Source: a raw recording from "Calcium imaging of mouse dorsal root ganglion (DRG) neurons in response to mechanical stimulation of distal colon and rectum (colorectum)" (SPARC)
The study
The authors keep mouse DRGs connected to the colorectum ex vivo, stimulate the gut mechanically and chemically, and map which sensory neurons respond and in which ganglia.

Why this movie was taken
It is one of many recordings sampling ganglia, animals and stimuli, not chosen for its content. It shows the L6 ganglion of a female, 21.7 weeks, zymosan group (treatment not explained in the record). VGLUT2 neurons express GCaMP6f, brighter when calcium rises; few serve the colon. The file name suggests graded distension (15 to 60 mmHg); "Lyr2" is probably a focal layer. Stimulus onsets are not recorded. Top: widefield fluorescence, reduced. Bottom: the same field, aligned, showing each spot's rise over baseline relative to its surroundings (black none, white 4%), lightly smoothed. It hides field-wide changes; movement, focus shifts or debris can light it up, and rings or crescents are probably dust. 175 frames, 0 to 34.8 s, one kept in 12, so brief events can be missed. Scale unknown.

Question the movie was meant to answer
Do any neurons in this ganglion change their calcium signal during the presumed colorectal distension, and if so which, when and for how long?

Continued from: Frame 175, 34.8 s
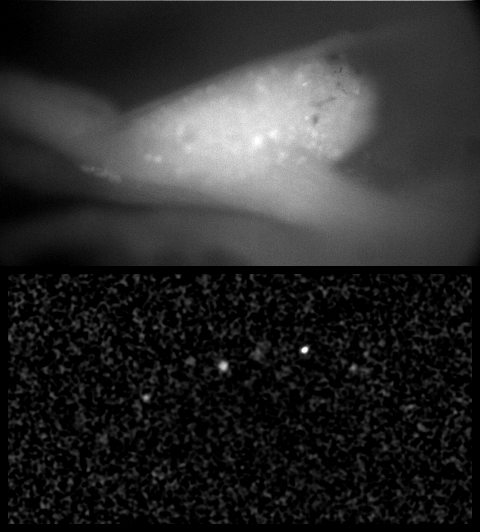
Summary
Sensory neurons in the L6 ganglion carry signals from the periphery; when they fire, calcium enters the soma and GCaMP6f brightens. Here a few scattered neurons rose and fell one after another while most stayed quiet. A tapered-end neuron began elevated, faded to background by about 10.6 to 11 s and rose again at the same place at 29.6 s. A blunt-end neuron was active from about 2 to 6 s, brightened repeatedly (11.2, 15.4, 16.8 and 18.2 s), gave its longest response from 22.6 to 29.8 s and burst once more at 32.2 s. A blunt-half cell was active from about 4.6 to 7.8 s and weakly again at 12 s. A different blunt-half cell crept up from 13 s, stayed weakly elevated and strengthened at 31 s. On the tapered side, one mid-ganglion cell rose slowly to 22.8 s and again from 28.2 s, its neighbour responded from 23.4 to 26.8 s, a blurred site followed, and another cell flared at 33.6 s. A third blunt-half cell rose from 30 s and was strongest at the end. Rises probably reflect spiking, and falls calcium clearance as firing slows.

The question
The movie answers this partly. Several neurons clearly changed calcium, for about one second to many seconds: the blunt-end and blunt-half cells at 5.8 s, the blunt-end cell again at 26.8 s, and the blunt-half and mid-ganglion cells at 34.8 s. Compact somata with opposite trends, in tissue that barely shifted, make movement a poor explanation for the strongest. Whether colorectal distension caused any of them cannot be decided, because stimulus onsets are missing and the cells did not rise together. In earlier work with this kind of preparation, distension came in 5 s steps and GCaMP6f resolved single spikes at low rates (PMC6513768), but nothing here marks such steps. One hint comes from two other recordings of this ganglion, one with distension and one with shear: the blunt-half and blurred sites rose together there near 5.5 s, and here they began within a second of each other, near 4 s. A shared input could do that, although tissue also moved at that moment in the shear recording. Slow, weak or diffuse signals, including those near debris, remain uncertain. Responses already under way at 0 s or unfinished at 34.8 s have unknown durations, and brief events may have been missed.

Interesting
1. The blunt-end site reactivated at the same position in bursts of unequal length. It is probably one neuron, firing spontaneously, following gut contractions or sensitised by zymosan, which makes the mouse colorectum hypersensitive in other work (PMC3477568). I am fairly sure of the recurrence, not the cause. Recording gut pressure alongside calcium, in treated and control animals, then blocking or cutting the colorectal nerve, would separate these; a nerve block silenced spontaneous signals in another ganglion (PMC11017743).

2. The tapered-end site faded with a time constant near 3 s at the start and dimmed gradually again after 32.2 s, while other cells fell within about a second. The matching position suggests the same neuron, with slow calcium clearance or waning low-rate firing. I am moderately sure of the difference; decay times also vary between other ganglion neurons (PMC6709205). Soma recording during imaging, or evoking a fixed spike train, would test it.

3. The early diffuse patch (5.8 s) lies where the blurred neuron appeared at 26.8 s, and the same place also brightened in three other recordings of this ganglion. It is probably a deep neuron active repeatedly, although tissue movement could recur there; my confidence is moderate. The mid-ganglion patch behaves differently, alternating between two neighbouring positions, as moving tissue would. Confocal or two-photon imaging at both depths would decide.

